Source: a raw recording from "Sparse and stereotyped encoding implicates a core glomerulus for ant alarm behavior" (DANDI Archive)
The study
The authors image odour-evoked calcium signals in the antennal lobe, the brain's first smell centre, of living clonal raider ants (Ooceraea biroi). They ask how alarm pheromones are represented across glomeruli and how alike this is between individuals. Ants received alarm pheromones, general odorants or paraffin oil (negative control).

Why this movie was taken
It is one of many recordings, from the general odorant set. A 60-day-old transgenic worker (ObirOrco-QF2, 15xQUAS-GCaMP6s, ie1-DsRed) expresses GCaMP6s in olfactory sensory neurons, whose axons end in glomeruli; brightness rises with calcium. Isopropanol (48%) is given from 2.3 to 7.3 s. Right antennal lobe; up is lateral, right is anterior, though the picture may be rotated or mirrored. Left panel: fluorescence, dim planes brightened. Right panel: largest rise (dF/F) among planes over the first two volumes, black 0% or less to white +150%; falls are not shown. Two-photon maximum projection of 8 of 33 planes (35-140 µm deep, 15 µm apart), so depths overlap. 40 volumes, about 1.2 s apart, 0-47.18 s; 0.385 µm per pixel. Sideways shifts were corrected, but movement or depth drift can cause speckle, patches or bright edges; bleaching is uncorrected.

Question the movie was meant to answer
Does fluorescence in the antennal lobe change around the isopropanol stimulus, and if so where, when and for how long?

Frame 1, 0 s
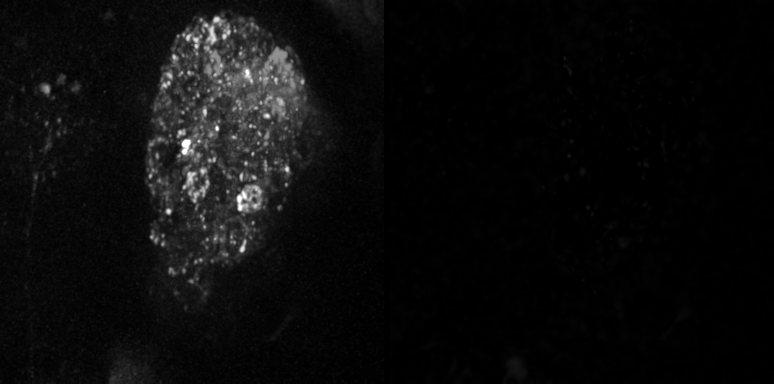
The antennal lobe is at rest, before the odour. Olfactory sensory neurons in the antenna send axons here, and in insects those carrying the same odorant receptor generally converge on one glomerulus, where they pass their signal to projection neurons and local interneurons. Clonal raider ants have about 500 glomeruli, so an odour can be encoded by which of them become active. Odorant opens receptor-Orco channels in the antenna, the axons fire, and calcium enters their terminals. Because Orco drives GCaMP6s, the fluorescence reports this sensory input, while the lobe's unlabelled output neurons stay invisible.

The labelled axons fill an oval neuropil packed with bright puncta, probably clustered terminals and varicosities. A few rounded clusters, one ring-like, probably mark individual glomeruli, though overlapping depths blur most boundaries. Brightness here combines GCaMP6s amount, axon density and resting calcium, so bright spots need not be active neurons. The change map is nearly black, with only faint specks, but this volume helps set its own baseline, so ongoing steady firing would not show.

Isopropanol, a small volatile alcohol, will test which glomeruli receive added input: a true response should fill a glomerulus-sized patch soon after 2.3 s.

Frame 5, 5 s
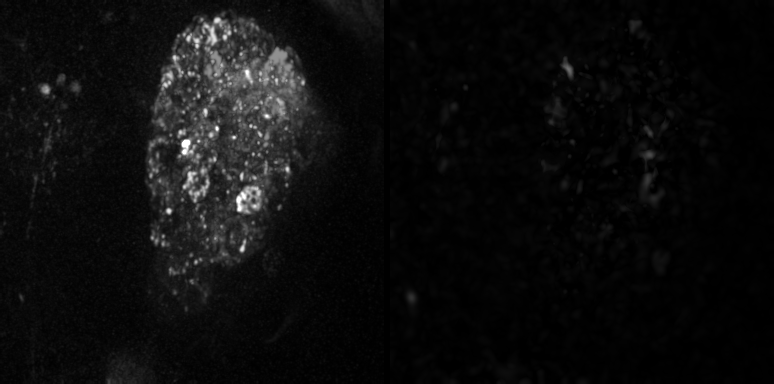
Isopropanol has been on for about 2.5 s, and sensory axons at a few sites may be starting to respond, although no glomerulus is clearly active yet. Once vapour reaches the antenna, receptor opening, spiking and terminal calcium entry should take well under a second: in flies, first spikes can follow odorant arrival by a few milliseconds (PMC6147046). Until now the faint rises have been scattered and have changed place between volumes. One at the lower edge of the ring-like cluster appears just as the odour valve opens, probably too early for a response, and is gone a volume later.

The rises at 5 s are still weak, roughly 10-20%, but several begin together: curving around that cluster's border, in a small patch above it, and along the lobe's flank. The lobe's anatomy matches the resting volumes better than it did at 2.4 s, so a large tissue shift is not the obvious cause. Even so, the cluster's outline changes slightly and small patches brighten outside the lobe, so a little movement in depth is possible. Real activity should persist in the same patches over the next volumes.

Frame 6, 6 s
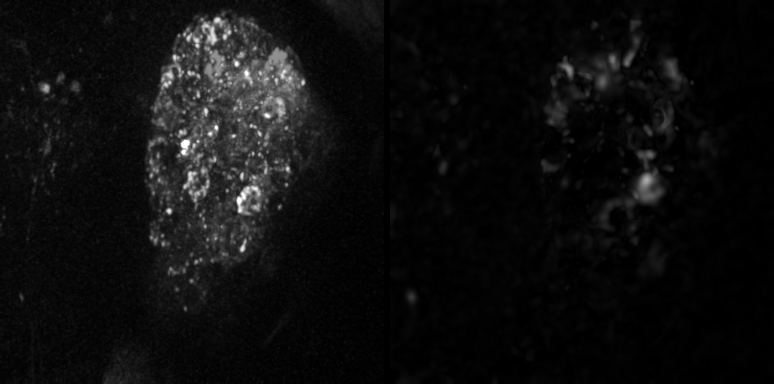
Sensory axons in several glomeruli are now probably responding to isopropanol, about 3.7 s after onset. Several places that rose faintly at 5 s have stayed put and strengthened, and the curved rise at the ring-like cluster has become a notched, glomerulus-sized patch about 7 µm across. It overlaps one side of the cluster and extends into dim neuropil beyond it, where GCaMP6s fluorescence itself is up by about a quarter, so the active axons may belong to a glomerulus lying beside or beneath the cluster. The delay probably reflects vapour travel or gradual build-up of receptor drive and terminal calcium.

Rises above 25% spread within one volume from about 1% to 9% of the lobe's projected area, with many patches at the broad end and crescents around other rounded units; one ring has become visible in the GCaMP6s fluorescence itself. In honeybees, sensory axons end mainly in a glomerulus's outer shell, so similar wiring could make active glomeruli look like rings.

Such a sudden, wide change is not all calcium, however. The cluster's core dims against its rim in the same volume and some puncta fade, so the lobe probably also moved in depth. The patch beside the cluster and the newly visible ring are the best candidates; their decay after 7.3 s would help separate calcium from a lasting shift.

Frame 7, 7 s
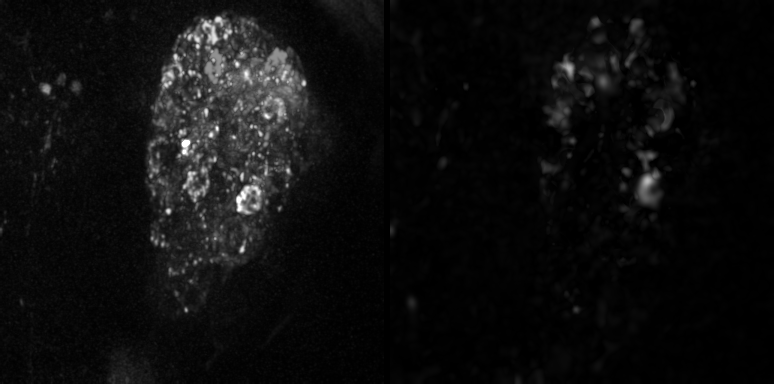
The sensory axons probably keep driving the glomerulus at or beside the ring-like cluster as the isopropanol pulse nears its end. Its calcium signal stays in place at roughly the same strength, and the dim neuropil just beyond the cluster brightens further, to about 30% above rest in GCaMP6s fluorescence, while the cluster itself gains much less. Such a hold fits continued receptor drive, with calcium entry roughly balancing removal, although GCaMP6s falls slowly and could smooth over a decline in firing. Presynaptic inhibition shapes sensory output in flies (PMC4994068), but nothing here tests it.

The patches along one flank of the lobe, the small one beside the cluster and the arc farther up also persist, so several glomeruli may share the input. In contrast, the crescent around the neighbouring unit has nearly vanished and a patch on the shoulder of the broad end has halved, which makes brief movement more likely there.

The main patch remains a thick crescent around a dimmer notch. Axons concentrated in the shell could produce this, but so could a depth shift; the fall after odour-off remains the key test.

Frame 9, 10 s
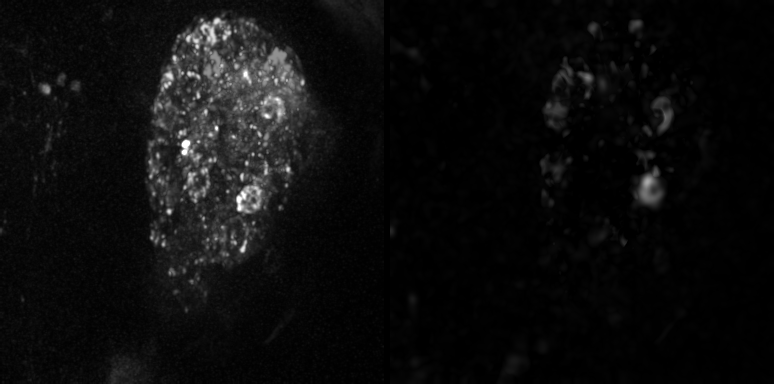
The sensory axons of the glomerulus at or beside the ring-like cluster still show raised calcium about 2.4 s after the isopropanol valve closed. Their rise dipped slightly just after odour-off, then recovered into a nearly complete ring around a dim core, as expected if terminals concentrate in the glomerular shell. A strong response reported by GCaMP6s could take a second or more to fade, but no net decline suggests continued input. If vapour arrived late, as the onset hinted, it should also leave late; lingering odorant or prolonged receptor firing would work too.

The other candidates now diverge. The arc farther up persists and stands out more cleanly. Most patches at the broad end have gone within two to three volumes, sooner than the arc and the main patch, which fits brief movement or weaker input there. The small patch beside the cluster and the brightest flank spot have weakened, and a faint patch has spread lower on that flank. A compact spot at the lobe's outer rim, which emerged between 5 and 7 s, remains. Different receptor types could stop firing at different times, but drift in depth could also mix gains with losses. The decay test is therefore unresolved: a lasting shift remains possible until the main signal falls.

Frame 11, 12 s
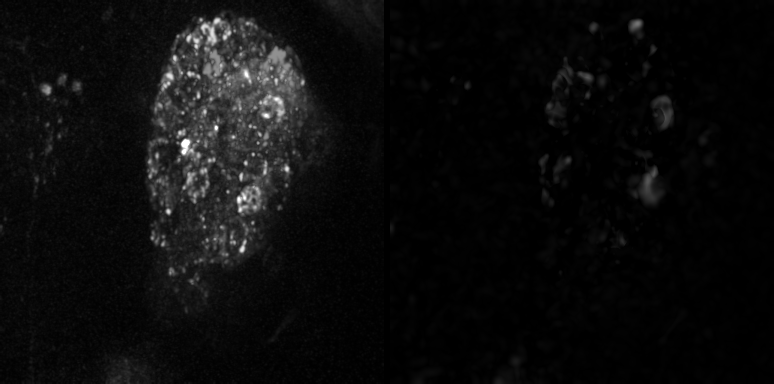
The sensory axons of the glomerulus at or beside the ring-like cluster are now losing calcium, the fall that the earlier notes were waiting for. Their rise weakens in two successive steps, to roughly half its 10 s strength, and both the cluster and the neuropil just beyond it dim in GCaMP6s fluorescence. As receptor drive wanes, channels in the terminals open less often, and pumps and exchangers can clear calcium faster than it enters. The decline starts about 3 s after the valve closed, similar to the delay at onset, so the odour pulse probably reached the antenna late but kept roughly its length. This favours a calcium response over a lasting shift, although the ring has also opened into a crescent, so some drift in depth may contribute.

The arc farther up has hardly weakened and now outlines an oval unit. Its axons may receive longer-lasting input. The irregular flank patches and the rim spot, which has strengthened since odour-off, could instead reflect displacement.

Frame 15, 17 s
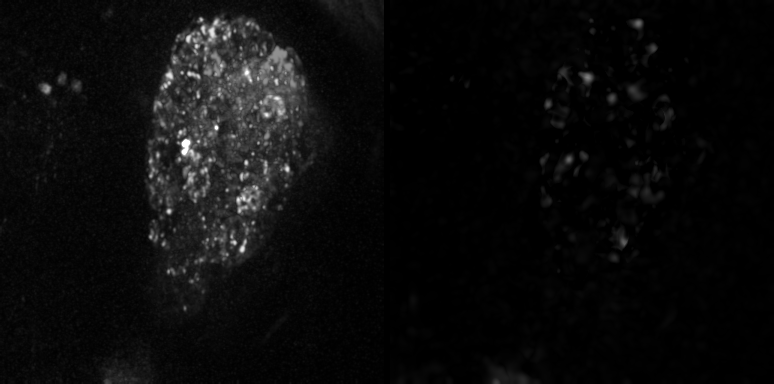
The sensory axons beside the ring-like cluster have lost most of their calcium rise by 17 s, and in the neuropil just beyond the cluster the fall is steady, roughly halving every 3 s from about 45% at 10 s to under 10%. The arc farther up also declines step by step, from about a quarter above rest to a tenth, and remains faintly visible. A gradual fall at two separate sites, each spread over several seconds, fits waning receptor drive and calcium clearance.

The part of the patch lying over the cluster behaves differently. It holds at about 30% from 13 to 16 s, while the main patch becomes a notched crescent, then breaks into faint fragments within one volume. The cluster's core is now brighter than its rim, the reverse of 6-7 s, so a tissue shift in depth probably shapes this part. Several small patches appear or strengthen from 15 s, including one low in the lobe and others along the flank, while labelled strands outside the lobe fade. These gains come 7-8 s after odour-off, so they are poor candidates for isopropanol responses, although delayed firing remains possible.

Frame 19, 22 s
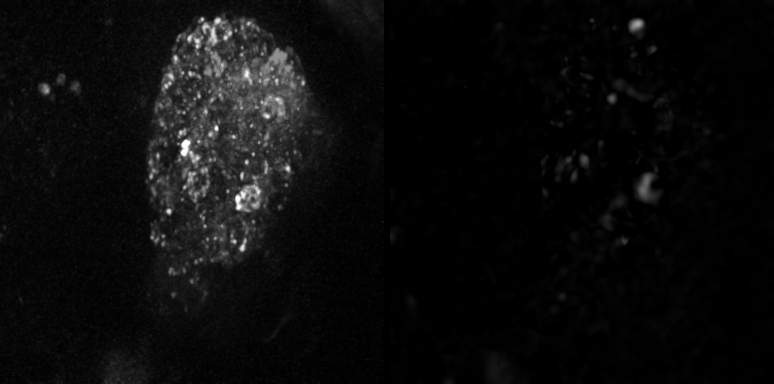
The rise over the ring-like cluster returns long after isopropanol ended, but the neuropil beyond it, where the earlier response was clearest, hardly takes part. A notched crescent returns at 18 s, weakens at 19 s, then grows to its strongest in this interval by 22 s, almost 15 s after the valve closed. It is narrower than the odour-period patch and sits on the cluster's edge; beyond the cluster the rise reaches only about 20%, less than half its odour-period level. A lingering odour should wane rather than rebound. Tissue moving back toward its earlier depth is therefore a likely cause, although spontaneous firing or a late burst in some neurons could also raise terminal calcium.

The cluster becomes sharper and brighter in GCaMP6s fluorescence and its core dims again, as in a depth change. The rise overlaps only one side of it and much of the ring stays near baseline, so an adjoining glomerulus or shifted axons may contribute. The arc farther up continues to fade to a few percent, with no rebound. Meanwhile, a round spot at the lobe's far edge strengthens, whereas the patch low in the lobe fades. Such mixed changes fit depth drift better than a coordinated odour response.

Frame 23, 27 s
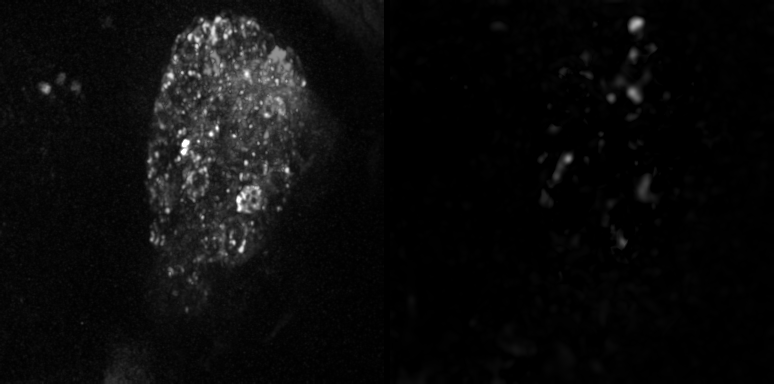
The lobe shows no coordinated return of odour input 15-20 s after isopropanol ended; its axon terminals change in separate places and directions. The rise on one side of the ring-like cluster shrinks to a narrower, weaker crescent by 27 s, although the cluster itself stays bright in GCaMP6s fluorescence. That mismatch supports the 22 s doubt that this patch simply reports the cluster's calcium.

Meanwhile, a compact spot farther up the lobe strengthens from 24 s to become one of the brightest rises, and a streak along the flank also becomes more prominent. Spontaneous firing in a few sensory neurons could raise calcium in their terminals like this. However, the flank streak and a pair of small spots above it strengthen, weaken and strengthen again between successive volumes, which better fits tissue rocking slightly in depth, or a small scan offset. The steadier growth of the upper spot could be slow drift or local activity; its timing makes an isopropanol response unlikely.

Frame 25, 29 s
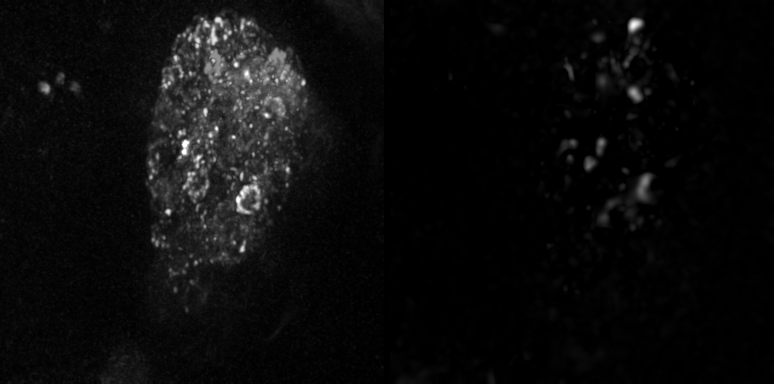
The lobe most likely shifts in depth between 28 and 29 s, bringing different stretches of sensory axon into the imaged planes. The flank streak almost disappears by 28 s. One volume later, small rises appear together at several sites: a group along the flank, thin strands farther up, and an arc beside the ring-like cluster, whose own crescent strengthens.

GCaMP6s fluorescence rearranges in the same step. The ring-like cluster changes from a clumped disc to an open ring with a dim core, while the unit below it loses its outline. Calcium entry should brighten existing terminals rather than redraw their anatomy. Brain movement driven by muscle or haemolymph pressure is a plausible cause, but it is not visible here.

This weakens my 10 s use of a ring with a dim core as support for odour activity, since similar geometry now appears over 20 s after isopropanol. The two compact upper spots largely hold through the rearrangement, so they may reflect lasting displacement or sustained local firing.

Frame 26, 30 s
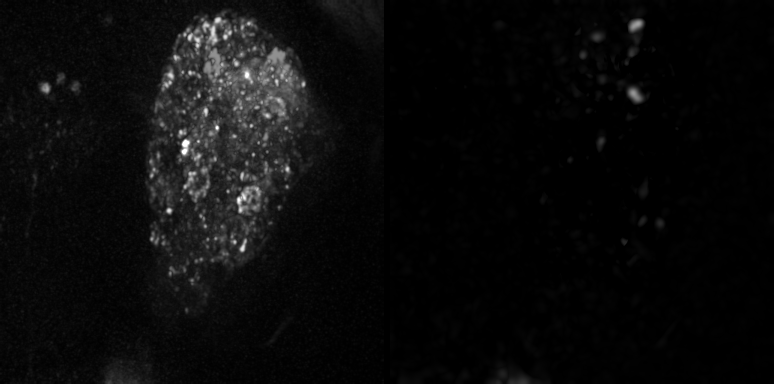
The sensory axons probably did not fire in a burst at 29 s: the lobe appears to have moved briefly and then shifted again within about a second. The flank group, the thin strands and the arc all disappear or nearly so by 30 s, and the crescent beside the ring-like cluster shrinks to a faint sliver. GCaMP6s decay could remove weak calcium signals this fast, but the anatomy changes in the same step. The cluster's open ring becomes a clumped mesh again, much as before 29 s, while fine puncta and a strand appear outside the lobe and a patch at the field's edge brightens. Calcium clearance would not reveal structures in separate tissue.

The two compact upper spots survive both rearrangements, the lower one almost unchanged. They are therefore less tied to this brief movement; sustained firing in a few axons is possible, though slow drift or terminals extending through several depths could also hold them steady. Neither spot tracks the isopropanol pulse.

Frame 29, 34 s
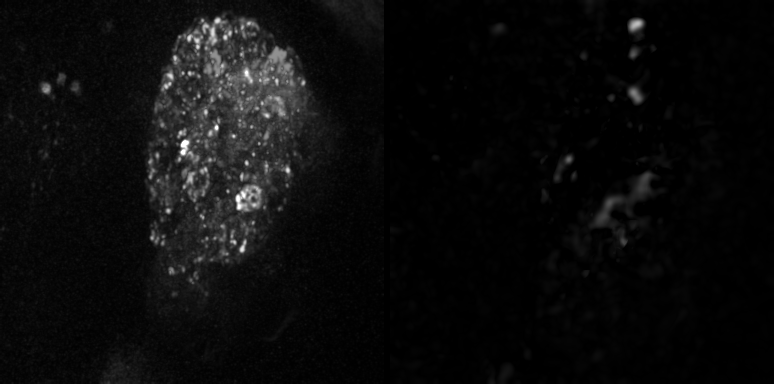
The neuropil around the ring-like cluster brightens late, almost 27 s after isopropanol ended. The sliver on the cluster's edge grows slowly through 33 s, then within one volume becomes a broad, moderate band running past the cluster into neighbouring dim neuropil. A burst in several sensory axon types could raise calcium across adjoining glomeruli like this. However, the band is irregular, fills no single rounded unit, and largely skirts the cluster. It also runs along the same side of the cluster as the crescent that came and went at 6 s and the arc at 29 s. The cluster meanwhile changes from a more open form at 33 s to a closed, beaded mesh, and puncta at the lobe's lower end thin out, so a renewed depth shift or tilt is the more likely cause. If so, the band should vanish as the anatomy shifts back; active terminals could fade without it.

On the opposite side of the lobe, a small spot strengthens stepwise and elongates by 34 s, which could be local firing or drift. The two compact upper spots barely change, so they still seem independent of these shifts.

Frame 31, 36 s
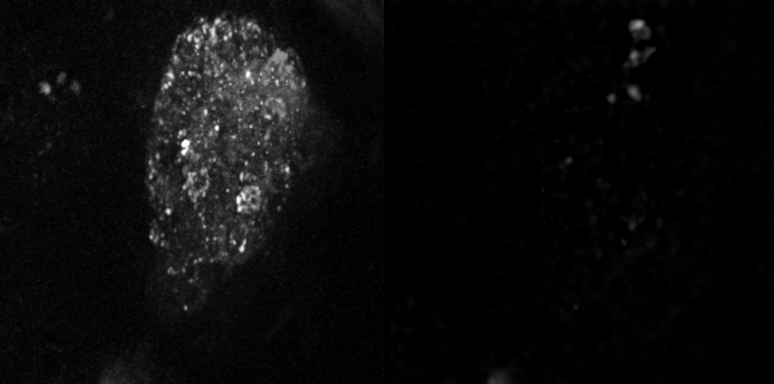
The late brightening around the ring-like cluster does not last, so it was neither a sustained return of odour input nor a lasting displacement. The band breaks up in two stages: its stretch through the dim neuropil fades to fragments within one volume, whereas the patch on the cluster's edge holds through 35 s and is lost by 36 s. The opposite-side streak briefly strengthens, then collapses to a dot.

Movement in depth remains the likelier cause, because the final loss comes with an anatomical change: by 36 s puncta return at the lobe's lower end, a rounded unit near the upper flank loses its outline, and strands outside the lobe fade, bringing the lobe closer to its resting appearance. However, the first stretch fades before the clearest change, and the cluster stays a beaded mesh throughout. My 34 s test is therefore only partly met, and a brief, weak calcium rise cannot be excluded.

The upper spots persist, but the top one broadens, a fainter one between the two spreads irregularly and a small neighbour strengthens. They are thus less independent of the shifts than I suggested, although local firing could contribute.

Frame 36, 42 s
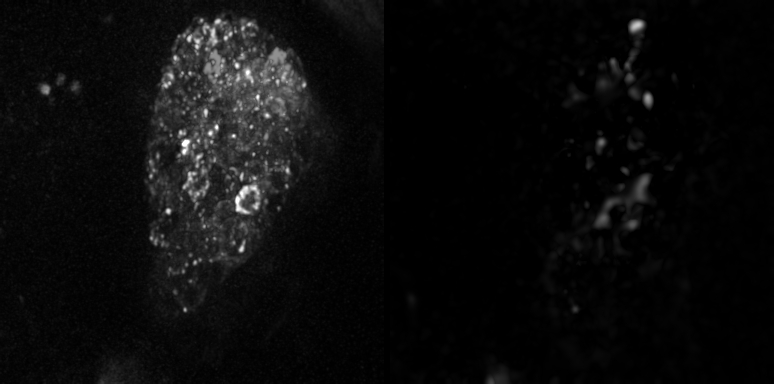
The lobe probably keeps rocking between a few positions in depth, which would repeatedly bring the same stretches of sensory axon into view. The band around the ring-like cluster returns at 38 s, gives way to a compact patch at 39 s, partly returns, nearly vanishes at 41 s, then comes back strongest at 42 s. Sites elsewhere recur too: the opposite-side streak appears at 38 and 40 s, whereas a neighbouring spot and branching strands farther up appear at 39 and 42 s. The cluster also changes from a mesh at 41 s to an open ring at 42 s. These recurrences strengthen the movement reading I left open at 36 s. Repeated bursts in several axon types remain possible, but they would not redraw anatomy.

One compact spot beside the lower upper spot emerges at 38 s and strengthens overall through these shifts, while its older neighbour dims by 42 s. Local calcium entry could do this, but so could slow drift; about 35 s after odour-off, an isopropanol response is unlikely.

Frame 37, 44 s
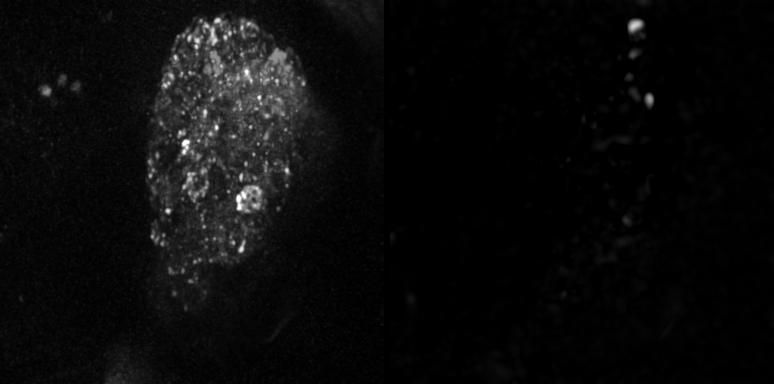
The sensory axons across most of the lobe show little or no calcium rise by 44 s, probably because the tissue has rocked back toward a depth closer to its starting one. The band around the ring-like cluster, the branching strands and the opposite-side spots nearly vanish together. Weak calcium signals could clear this fast, but the cluster again changes from an open ring to a clumped mesh, the lobe's lower tip loses its outline, and a strand appears outside the lobe. A mesh and an outside strand also accompanied the fading at 30 s, which strengthens the idea of recurring positions. Falls are not mapped, so bleaching or reduced firing could also be hidden in the dark areas.

The top spot and the newer compact spot below it remain bright, while the latter's older neighbour stays faint. These two sites probably reflect slow displacement or sustained activity in a few terminals. Almost 37 s after odour-off, neither supports an isopropanol response.

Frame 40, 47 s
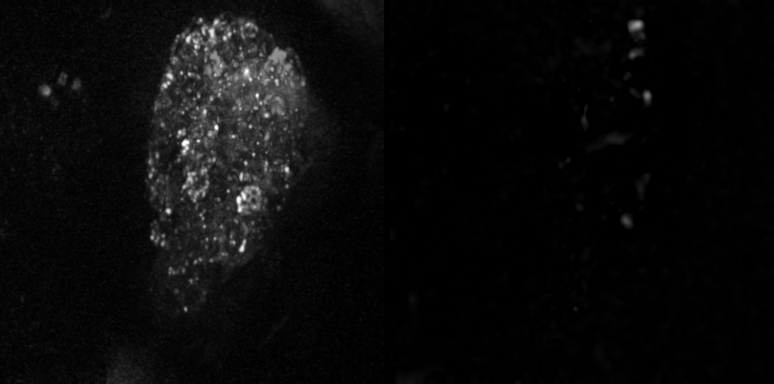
The lobe ends the recording with little sensory input above its starting level, almost 40 s after isopropanol ended. The ring-like cluster keeps its clumped mesh, so the tissue probably stays near one depth, although a faint streak across the upper neuropil grows until 46 s and then weakens slightly. Small patches around the cluster come and go, while the spot at its lower edge, already present in several volumes since 39 s, persists to 47 s. It was brightest when the lobe shifted at 42 s, so drift is the likelier reading, although activity in a few terminals remains possible.

The top spot persists and the newer one below it dims modestly, so the latter is not simply accumulating drift.

Overall, the strongest candidates for an isopropanol response are the rise in the neuropil beside the ring-like cluster, from about 6 to 16 s, and the arc farther up, which rises over the same seconds, fades smoothly and never returns. Their timing suits delayed receptor drive. The later recurrences lie mostly on the cluster's edge and coincide with redrawn anatomy, so they weaken the case less than they first seemed to; this trial alone still cannot establish it.

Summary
Odorant opens receptor-Orco channels in antennal sensory neurons. Their axons then fire, and calcium enters terminals in particular glomeruli, where GCaMP6s reports it. At rest, the labelled axons formed a punctate neuropil with little measured change. Isopropanol began at 2.3 s; weak rises of 10-20% started together at several sites at 5 s. From 6 s, rises above 25% covered about 9% of the lobe's projected area. Some of this, especially at the broad end and around a neighbouring unit, was gone within one to three volumes and probably included movement. Two sites behaved like odour responses: a glomerulus-sized patch in the neuropil beside the ring-like cluster, where GCaMP6s fluorescence itself rose by up to a third, and an arc farther up that outlined a ring. Both held until about 10 s, then faded over several seconds.

From 18 s, rises recurred without odour, mostly on the cluster's edge, including a band at 34 s and again at 38-42 s. Rearranging anatomy suggests the lobe rocked in depth. By 47 s most of the lobe was near or below its starting level, but a few compact spots remained raised.

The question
Probably yes. The best candidates are the patch beside the ring-like cluster and the arc farther up. Both rise from about 5-6 s, stay high until about 10 s and are mostly gone by 17 s, so they last about 10 s. Flank patches are weaker candidates, and falls are hidden. Later signals at 22, 29, 34 and 42 s sit mostly on the cluster's edge and largely accompany changed anatomy, whereas the arc never returns. Other recordings from this ant support this reading: a second isopropanol trial raises the same two sites from 5 s, while propionic acid leaves both near zero through 15 s yet strongly drives a different glomerulus. Two trials in one moving ant remain thin evidence, and no paraffin oil trial was seen. Sparse input would fit this ant's age: 48% isopropanol often drove very broad responses in two-week-old ants but not in two-month-olds (PMC11265976).

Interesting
1. The main rise starts and declines about 3 s after the valve opens and closes. Matching delays could mean slow vapour delivery rather than slow neurons. Confidence is moderate: the second isopropanol trial starts similarly late, though its rise fades more slowly, and related recordings from this ant species treated the first five volumes as baseline because responses were not usually detected earlier (PMC11265976). Measuring vapour at the antenna with a photoionisation detector during faster imaging would test it.

2. A spot at the lobe's rim emerges between 5 and 7 s, keeps growing until 29 s and stays raised to 47 s. Its start during the odour is tempting, but the second isopropanol trial shows no lasting rise there, so slow displacement or unrelated local activity is more likely. Confidence in an odour response is very low. A calcium-insensitive marker imaged in the same terminals, with paraffin oil trials, would separate these.

3. Some rounded units look like rings with dim cores, perhaps because sensory axons end mainly in glomerular shells. Confidence is low for the wiring: the ring-like cluster alone swings between a core brighter than its rim and one much dimmer as the lobe shifts. Finer depth stacks with synaptic and projection-neuron labelling would show which processes occupy the core.

